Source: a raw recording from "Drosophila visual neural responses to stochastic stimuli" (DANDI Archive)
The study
The authors altered ion channel expression in single cell types of the fly motion-detection circuit and asked how the timing of excitatory and inhibitory inputs sets speed tuning. T4 (light edges) and T5 (dark edges) are direction-selective; T4 receives excitation from Mi1 and Tm3 and inhibition from Mi4 and CT1.

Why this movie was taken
It is one of many two-photon recordings across genotypes, collected to compare T4/T5 responses to visual stimuli. This living female carries RNAi against the potassium channel slowpoke in Mi1; the neurons imaged are T4 and T5 in the optic lobe, expressing GCaMP6f (brighter as calcium rises). Left: fluorescence, fixed contrast. Right: dF/F against each pixel's 25th percentile in this clip, -34.4% (black) to +475.9% (white), dim pixels damped. The clip covers 0 to 59.69 s in 195 frames, each averaging 4 raw frames (about 0.31 s), the first 780 of 12762. Times assume 13 Hz; the series header says 3 Hz, taken as an error. Frames appear already motion-corrected, which can leave black margins and jumps; 1 px smoothing. Stripes or uniform flicker are probably stray stimulus light. The stimulus during the clip and the scale are not recorded. The clip was not chosen for its content and may be uneventful.

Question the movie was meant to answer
Does T4/T5 calcium change during the session in this fly, and if so where and when?

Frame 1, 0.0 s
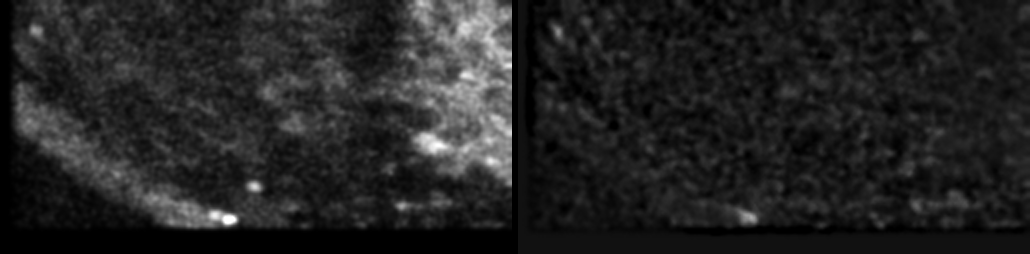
T4 and T5 are the first strongly direction-selective neurons in the fly's ON and OFF motion pathways. T4 dendrites in medulla layer 10 compare inputs from neighbouring points in space: Mi1 and Tm3 provide excitation, Mi4 and CT1 inhibition, and their relative timing helps set the preferred direction and speed. T5 does a similar computation for dark edges in the lobula, and both send axons to direction-specific layers of the lobula plate, stacked from front to back (PMC5582866). Slowpoke is a calcium-activated potassium channel that helps repolarise cells, so knocking it down in Mi1 should alter the timing of excitation reaching T4. T5 lacks this direct Mi1 drive, which makes it a useful comparison.

GCaMP6f outlines a curved neuropil band, a dim mottled region inside it and a brighter, patchy territory opposite. The band is probably a dendritic layer and the mottled region probably lobula plate with the axon terminals. The bright territory has round dark gaps and sends fibres toward the mottled region, as the T4/T5 cell-body rind would, but the frame alone cannot settle this or separate T4 from T5. The neurons are mostly near their resting calcium: dF/F is low and grainy throughout, including over the bright territory, whose brightness therefore reflects indicator level or resting calcium rather than a response. Only small spots at the band's lower end and near its upper edge stand slightly above baseline, and a single frame cannot distinguish activity there from residual movement.

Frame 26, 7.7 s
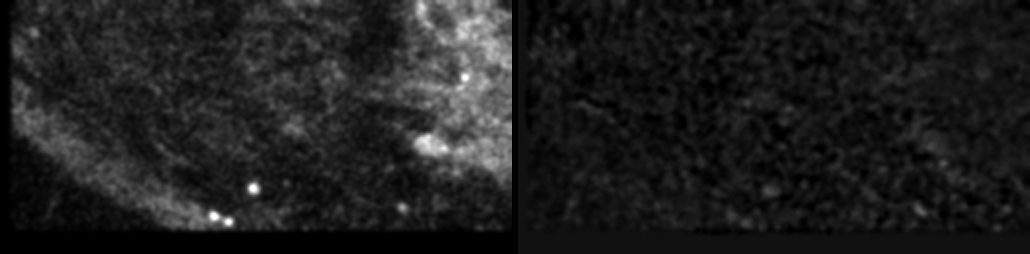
T4 and T5 stay close to their calcium baseline for these 7.7 s. Neither the curved band nor the mottled region that probably holds the lobula plate terminals shows a coordinated rise, and the bright territory's patchy brightness persists while dF/F stays low. The faint background light, including that outside labelled tissue, stays level too, so no large change in stimulus brightness is evident. In other flies, these neurons respond weakly without motion in their preferred direction, so quiet is plausible here. Nor does the quiet show that Mi1 slowpoke knockdown leaves T4 unaffected: dF/F hides a steady shift in resting calcium, and altered input timing should emerge mainly during motion.

The small spot at the band's lower end dims over the first few seconds, while a spot beside it and one in the bright territory become rounder and sharper and then persist. Opposite changes without a transient in the surrounding neuropil suggest slight tissue movement or refocusing more than calcium signalling, which weakens the case for activity at the band's end.

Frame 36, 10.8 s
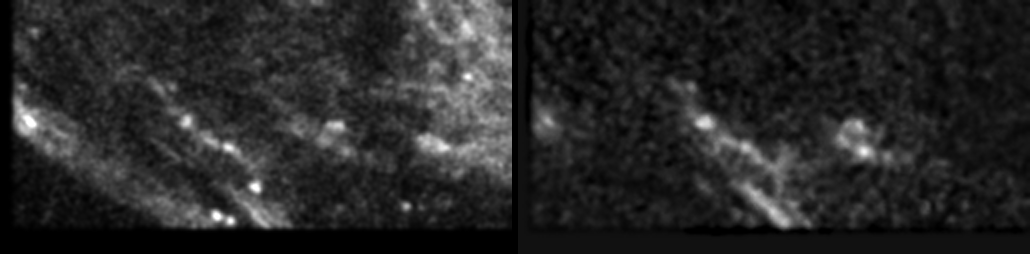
A group of T4/T5 processes now enters a real calcium response. From about 8.5 s the background brightens evenly, even outside labelled tissue, probably stray light from a brightening stimulus. Fibres near the band's lower end begin to rise by about 9.8 s and strengthen by 10.2 s. By 10.8 s they are joined by a beaded process parallel to the band, a small cluster nearer the bright territory and a patch at the band's upper end. GCaMP6f jumps within about half a second, while nearby bright spots barely move, so calcium entry explains this better than tissue movement.

The response is local: most of the band and the bright territory stay near baseline. T4 and T5 are retinotopic, so a moving edge reaching part of the visual field could recruit separated arbors this way. If the screen is brightening, it is a light edge and the responders are probably T4. The beads are probably axonal swellings in a lobula plate layer running parallel to the band, and the patch in the band may be the matching dendrites. Any effect of Mi1 slowpoke knockdown cannot be read without a control.

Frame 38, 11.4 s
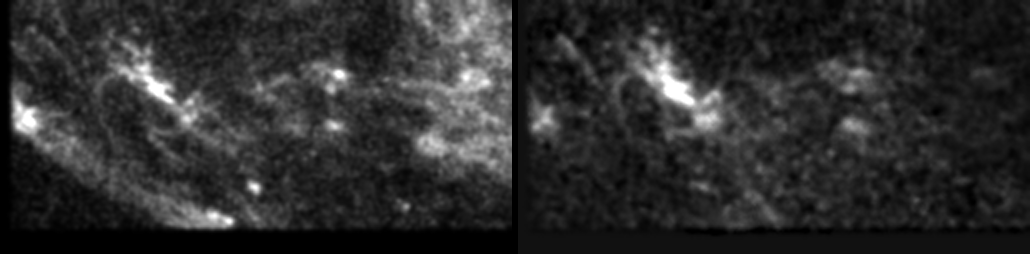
The response moves through the T4/T5 arbors instead of rising everywhere at once. Calcium falls in the process near the band's lower end while the strand's upper part jumps to the top of the dF/F scale at 11.1 s. By 11.4 s the strand's middle beads have faded too, and activity has spread into a tuft and thin fibres farther up. The bright spot near the lower end stays put, so a focus shift is unlikely to explain the whole sequence.

This handover fits an edge crossing neighbouring points of the retinotopic map, each driving its own T4/T5 cells in turn; a calcium wave along one neuron is less likely, since it should not leave separate patches switching independently. The beaded "process" I described is therefore probably a row of arbors from several neurons. The cluster nearer the bright territory changes its active spots from frame to frame, perhaps a second part of the same map. The fast fading suits GCaMP6f after brief drive, but cannot reveal the knockdown's effect.

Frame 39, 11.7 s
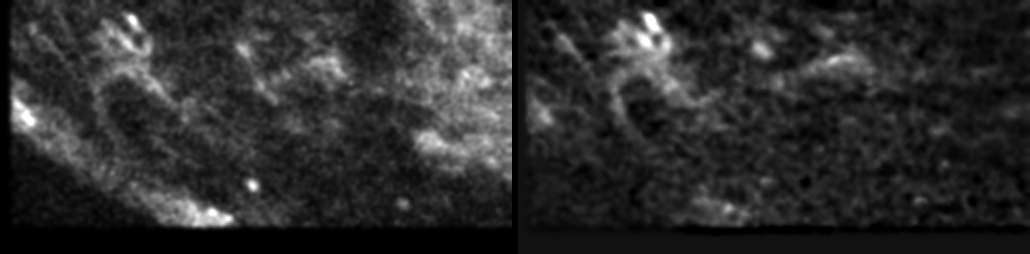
The T4/T5 response keeps moving up the strand. Within one 0.31 s step, the upper segment that was saturated at 11.4 s drops to a modest dF/F, while the tuft beyond it rises from moderate to the top of the scale in several separate spots. The cluster nearer the bright territory shifts the same way: its lower spot fades, its upper part remains active as an arc, and a new spot appears between it and the tuft. Matching progress in two separated places strengthens the case for an edge crossing parallel retinotopic maps, perhaps in different lobula plate layers. The background light is still raised, which again suggests a light edge.

A thin fibre curving away from the tuft also brightens, probably a neurite carrying calcium from active arbors. The strand's loss is fast even for GCaMP6f, and the whole tissue does shift slightly in this step, so movement may exaggerate it. The shift is only about a tenth of the distance the activity travels, however, and cannot produce the handover. Most of the bright territory remains near baseline.

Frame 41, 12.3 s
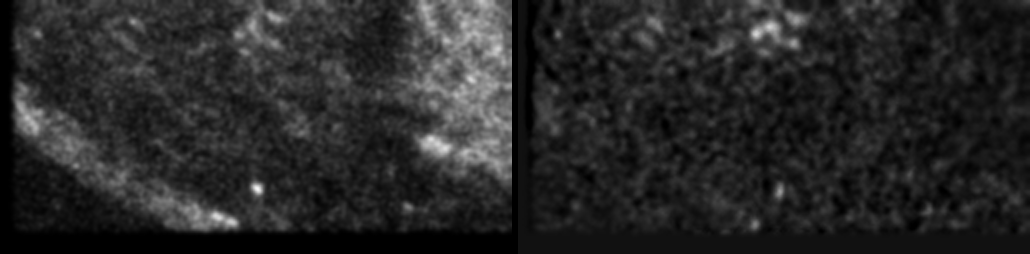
The T4/T5 response is ending in one row of arbors while its last stage plays out in the other. Calcium in the tuft drops by about half at 12.0 s and is near baseline by 12.3 s. The inner cluster's arc fades too, but the single spot beyond it grows at 12.0 s into a branched group of spots, which is dimmer yet still active at 12.3 s. Both rows have therefore progressed the same way, with the inner one probably lagging. This fits an edge leaving this part of the retinotopic map, though activity could continue outside the field.

At 12.0 s the curved neurite can be followed from the tuft toward the band, so it may be an axon linking dendrites there to lobula plate terminals; it fades by 12.3 s. The steady bright spot shifts slightly at 12.3 s, so movement may exaggerate the final drop, but most of the decline came before. Clearance within about 0.6 s suggests the drive was brief.

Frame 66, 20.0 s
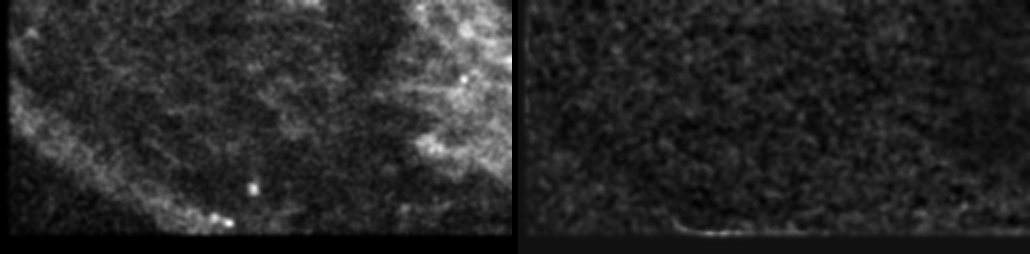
The T4/T5 arbors return to rest and show no further sweep. The last active group, in the inner row, is back at baseline by 13.5 s, and neither row shows a lasting rise through 20.0 s. Faint resting fibres near the earlier strand and inner cluster remain visible, so loss of focus alone is unlikely to explain the silence. Another sweep lasting about 2.5 s should have been noticeable, although a brief flash in one arbor could have been missed.

The background light, by contrast, stays up: it reaches a plateau around 14 s and holds it. The screen probably became bright as one light edge crossed it and then stayed still. The neurons therefore signalled the edge's passage and not steady brightness, as expected of motion detectors, and cleared their calcium once it had gone. Mi1 slowpoke knockdown did not produce obvious sustained activity in these arbors, but subtler timing effects remain untested. The thin rise below the band at 20.0 s follows the image margin and reflects tissue shift, not calcium.

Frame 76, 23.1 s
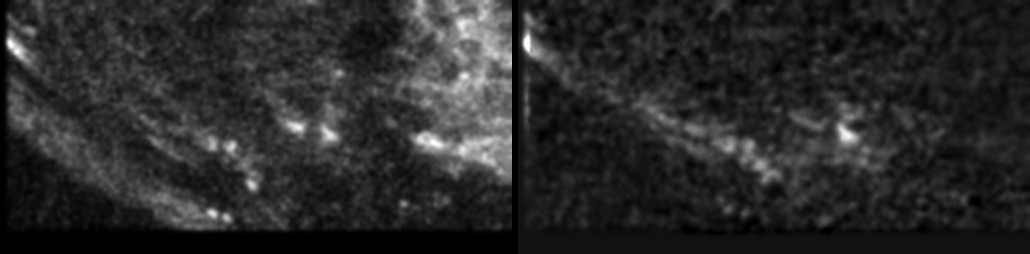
T4/T5 neurons enter a second response after about nine quiet seconds, while the background light falls, so the stimulus is probably now a dark edge driving mainly T5. A small curved process farther up the field brightens modestly between 20.3 and 21.8 s and fades. Calcium then rises in the process beside the band's upper end from 22.2 s. By 22.5 s it is strong there, with thin streaks leading down to the lower strand and a fibre at the foot of the inner row. By 23.1 s a row of beads along the lower strand and spots in the lower inner cluster are active.

The terminals in both rows are thus first recruited at their low end, as in the first sweep. The process beside the band's upper end looks like an axon joining these low arbors, and an early signal there would not mean that the map is being crossed downward. It was quiet when the first response began, and the fibres past the band's lower end that led that response barely rise now. T4 and T5 axons arriving by different routes would explain this. The tissue shifts slightly at 23.1 s, but the selective rises in separate fibres favour calcium entry.

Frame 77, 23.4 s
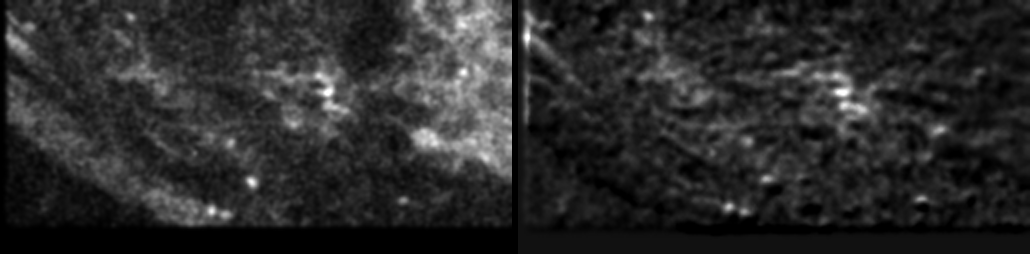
T4/T5 activity moves up the map in both rows. In the inner cluster, the spot active at 23.1 s gives way within one step to a branched set of spots and thin fibres higher up. Along the strand, the upper-end process and lower beads fade, while a weak, diffuse rise appears near the earlier tuft. The background light is still falling, in keeping with a dark edge and T5.

Tissue movement complicates the detail. The image margin moves, the whole field shifts, and several bright spots, including those at the band's lower end, show false rises in dF/F along their edges. The shift is less than a tenth of the distance between the old and new active arbors, however, so it cannot account for the jump. New retinotopic arbors are probably being driven, with refocusing adding some of the faint fibres.

The matching upward step in two separate rows fits an edge crossing the retinotopic map in the same direction as the first.

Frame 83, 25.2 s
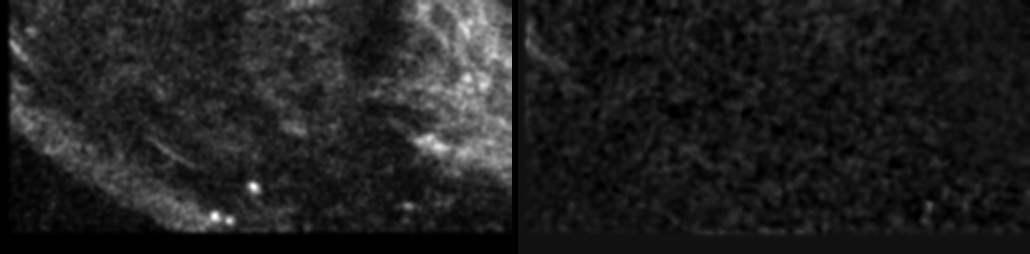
The second T4/T5 response finishes by moving up both rows of arbors, then calcium returns to baseline. At 23.7 s the tuft's patch strengthens, while the inner cluster's brightest spots give way to fibres slightly higher up. By 24.0 s the tuft is fading and the inner row is only faintly active near the field's upper edge. A compact group of arbors there flares at 24.3 s, dims at 24.6 s and is near rest by 24.9 s.

The tissue shift has largely reversed by 24.0 s and the steady bright spots hold their places, so this final flare is probably calcium entry. From 22.5 s to this point the response runs upward in both rows with the inner row finishing last, at much the same pace as the first sweep. The background light has meanwhile fallen almost to its starting level. The simplest reading is a dark edge following the path of the earlier light edge, driving T5 subtypes that share lobula plate layers with the T4 cells seen before. These presumed T5 arbors also clear quickly.

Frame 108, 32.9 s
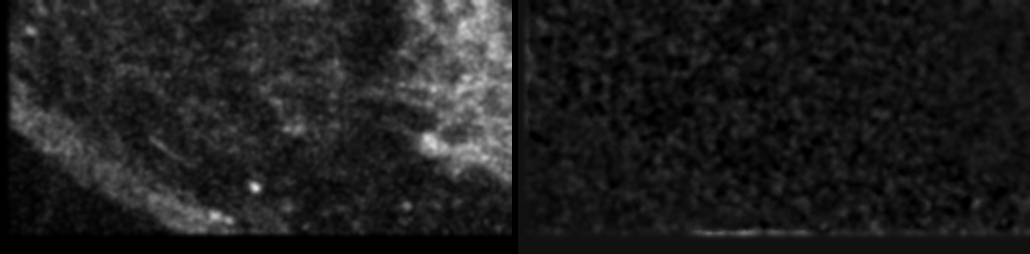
T4 and T5 stay near rest for almost eight seconds after the second response, with one brief, local exception. Neither row of arbors repeats the sweep, and the bright territory shows no coordinated rise. The background light stays low and level until it begins to rise again at about 32.5 s, so the screen was probably dark and still.

The exception comes at 30.8 to 31.4 s. The process beside the band's upper end, the fibre parallel to the band and a compact swelling just beyond the lower strand brighten together, roughly doubling in the upper process and the swelling, and fade within about a second. The steady bright spots and the texture of the bright territory do not change, so a small calcium event in a few axons is more likely than refocusing, though the latter cannot be excluded. The process and fibre were active early in the second response, so the same low-map axons may have fired without an obvious change in the stimulus. One event cannot be tied to the Mi1 knockdown. The paired spots at the band's lower end dim by 32.9 s, probably through slight refocusing.

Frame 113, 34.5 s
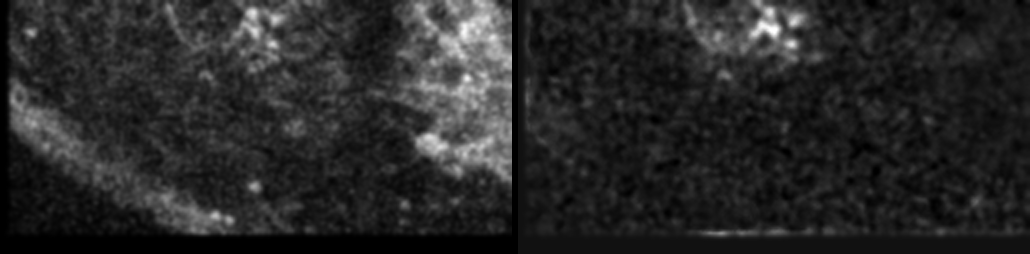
T4/T5 neurons enter a third response, this time starting at the end of the map where the first two finished. Two separate spots near the field's upper edge brighten together at 34.2 s after no hint of a rise at 33.8 s. By 34.5 s calcium fills a knot of arbors just below and a curved process beside them, with a fainter isolated spot farther down. The band and bright territory show no matching rise. The background light has been climbing since about 32.5 s, so this is probably a light edge and mainly a T4 response.

Recruitment spreading down from the edge suggests an edge moving the opposite way across the retinotopic map, perhaps driving another T4 subtype, but two steps are too few to establish a direction. The resting fibre by the band and the steady bright spot fade at 34.5 s, so a focus shift may alter which arbors appear; the new spots preceded most of that change.

Onsets near 9.8, 22.2 and 34.2 s are about 12 s apart, each with a change in background light, which favours scheduled visual stimuli over spontaneous activity caused by the Mi1 knockdown.

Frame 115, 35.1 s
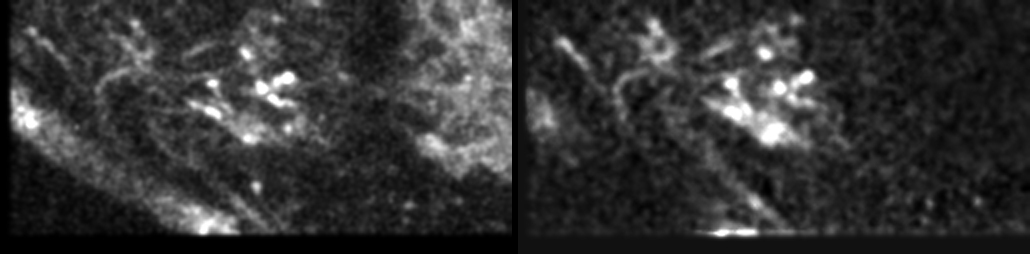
The third T4/T5 response now travels down the map, with calcium handed from arbor to arbor opposite to the first sweep. At 34.8 s the knot near the upper edge is still active as a beaded chain below it switches on; by 35.1 s that knot has faded to one strong spot, while the arbors lower down reach the top of the dF/F scale. Most of these arbors lie between the outer and inner rows, in a strip that stayed largely quiet during the upward sweeps. Reversed direction and a different strip together fit an edge crossing the map the other way and driving T4 subtypes that end in other lobula plate layers.

The outer row recruits tuft arbors too, more weakly, and the curved neurite fills again along with a straight fibre beside it. A patch at the band's upper end rises at the same time, as it did with the first light edge, supporting a link between these axons and dendrites there. The rise at the band's lower edge is less secure, because it follows the image margin and resting structures lost at 34.5 s also return.

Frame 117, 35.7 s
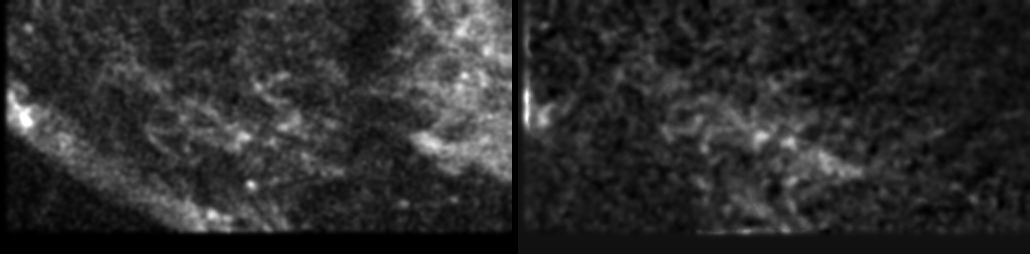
The third T4/T5 response reaches the lower part of the middle strip and then falls away. At 35.4 s calcium has dropped in the upper arbors and the tuft, while the lowest arbors of the strip stay at the top of the dF/F scale. By 35.7 s these have dimmed too, leaving two weak spots and a faint patch just beyond them, farther down and toward the bright territory. The continued downward order supports a sweep opposite to the first.

At 35.4 s a hooked fibre beside the active arbors fills, in line with fibres running to the band's lower end. It resembles the curved neurite near the tuft, so these are probably axons serving successive map positions, and the lower fibre's rise now looks like calcium. These lower fibres also filled with the first light edge, so they may be T4 axons.

The final fall within one step is steep even for GCaMP6f, so slight refocusing may add to real clearance. The patch at the band's upper end declines gradually over the same steps while the tissue barely shifts, so it is probably calcium in the band's dendrites, apart from the thin line at the image margin.

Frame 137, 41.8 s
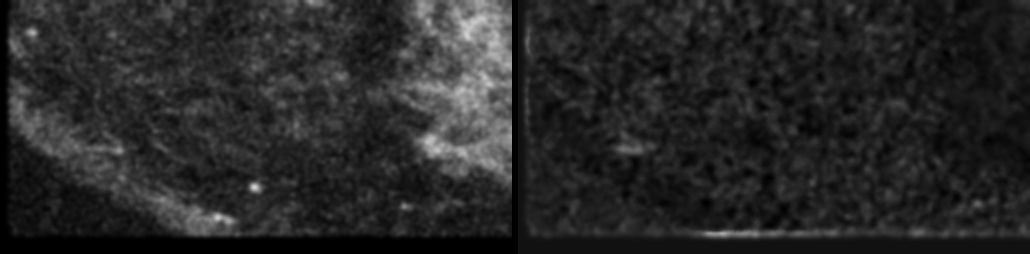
T4/T5 arbors finish the third response and return to rest. By 36.6 s calcium is near baseline in both rows. Only a thin fibre near the band's lower end and faint traces beyond the lowest arbors stay slightly raised, and these are gone by 37.8 s. The fibre outlasting the arbors at the end of the downward sweep fits an axon serving the last map positions reached, although its slight rise could also be refocusing. The rise at the band's upper end fades over the same period.

Both rows then stay quiet through 41.8 s, so the reversed sweep, like the upward ones, leaves no obvious lingering calcium under Mi1 slowpoke knockdown. The silence also fits the roughly 12 s spacing, which would put the next onset near 46 s.

A short process beside the band brightens weakly at 40.9 s and remains at 41.8 s. Resting fibres there sharpen with it while the band dims, so a small focus change is more likely than a new response, though weak local drive is possible.

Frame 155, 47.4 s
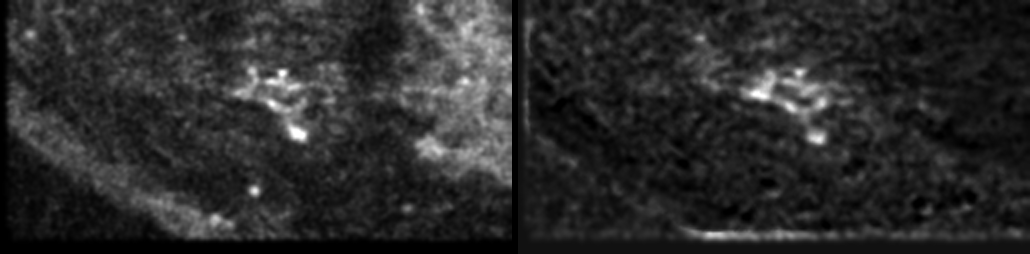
T4/T5 neurons enter a fourth response, again starting at the upper end of the map and moving down. The background light has been falling since about 45 s, so this is probably a dark edge, and a T5 response. Arbors at the field's very edge rise between about 44.6 and 45.5 s and fade, a strong knot with a thin fibre trailing down from it appears at 46.5 s, and by 47.4 s calcium has left that knot for a branched group lower down and a compact spot below it. The tissue shifts slightly at 47.1 to 47.4 s, far less than the activity travels, so this is calcium passing between arbors.

The order and pace repeat the third sweep, which fits another edge in that direction, and a main onset about 12 s after the last supports scheduled stimuli. The arbors again lie mainly in the middle strip, between the two rows used by the upward sweeps. The outer row shows only a faint, diffuse rise near the tuft, as expected if its lobula plate layer prefers the other direction, though focus could hide outer arbors. The weak process beside the band faded before this response, so it was probably unrelated.

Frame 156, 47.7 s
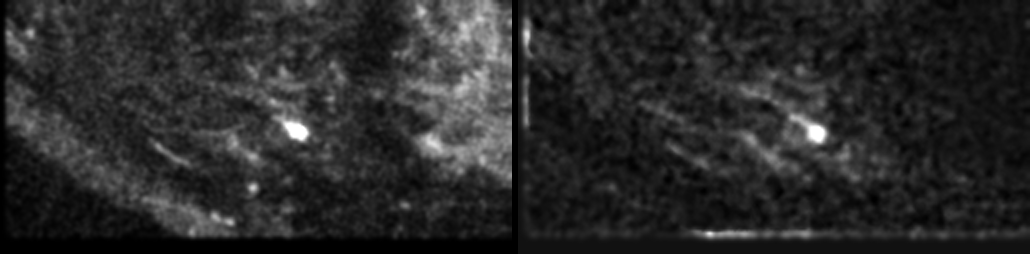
The fourth T4/T5 response passes to the lower end of the middle strip. Within one 0.31 s step, calcium in the branched arbors falls to a faint trace, while the compact spot below them stays in place, enlarges and reaches the top of the dF/F scale. This continues the downward order of the third sweep, as expected if an edge is driving successive points on the retinotopic map. A thin process now joins the spot and runs up toward the band side, so the spot is probably a terminal swelling on an axon, like the one the hooked fibre suggested at 35.4 s.

Several oblique fibres between the cluster and the band also rise modestly, together with the resting fibre beside the band and the process at the band's upper end. The last two were active early in the second response, the other one with falling light, when the lower map was being driven. They are therefore probably T5 axons serving these low positions. The tissue settles back slightly in the same step, so refocusing may add to the rises and steepen the branched group's fall.

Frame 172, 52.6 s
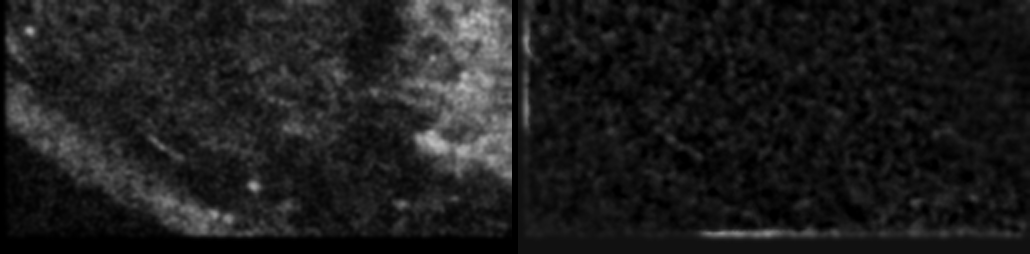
The fourth T4/T5 response takes one more step down the map and ends. At 48.0 s the saturated swelling dims and a new compact spot below it, just beyond the lower strand, jumps to the top of the dF/F scale; it fades at 48.3 s and is near baseline by 48.9 s. The downward sweep therefore continues to a further arbor before the arbors return to rest. The first swelling stays faintly visible at its resting brightness, so it cleared its calcium rather than simply leaving focus. The background light falls to its low level by about 49 to 50 s and stays there.

The process beside the band's upper end brightens with these last arbors, peaks at 48.3 s with thin streaks leading toward the lower strand, and fades over about 3 s. It led the second response, when a dark edge probably entered at the low end, and it closes this one, when the edge leaves there. A T5 axon serving the low map positions would behave this way in both. Its slow tail lies close to the image margin, so movement may prolong it. If the spacing holds, the next response should begin near 57 to 58 s.

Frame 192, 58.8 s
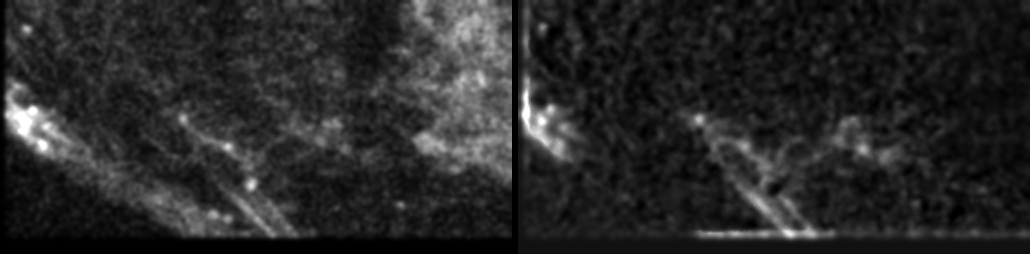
T4/T5 neurons enter a fifth response, and calcium rises in the band itself more strongly than before. The background light climbs again from about 57 s, so this is probably another light edge and a T4 response. Only faint fibres show at 57.8 s, which could be slight refocusing. By 58.8 s a cluster of spots fills the band's upper end, together with beads along the strand, two parallel fibres passing the band's lower end and an arc in the inner cluster. The steady bright spot stays near its place and the rest of the band remains near rest, so selective calcium entry explains this better than tissue shift.

The same part of the band rose with the two earlier light edges and not with the dark ones. This supports the band as a T4 dendritic layer, with the parallel fibres probably T4 axons and the rows their terminals, though these need not be the same cells. The set of structures closely matches the start of the first response, which suggests that the same stimulus has returned, though one step gives no direction. Onset near 58 s keeps the roughly 12 s spacing. Mi1 knockdown's effect remains unreadable without a control.

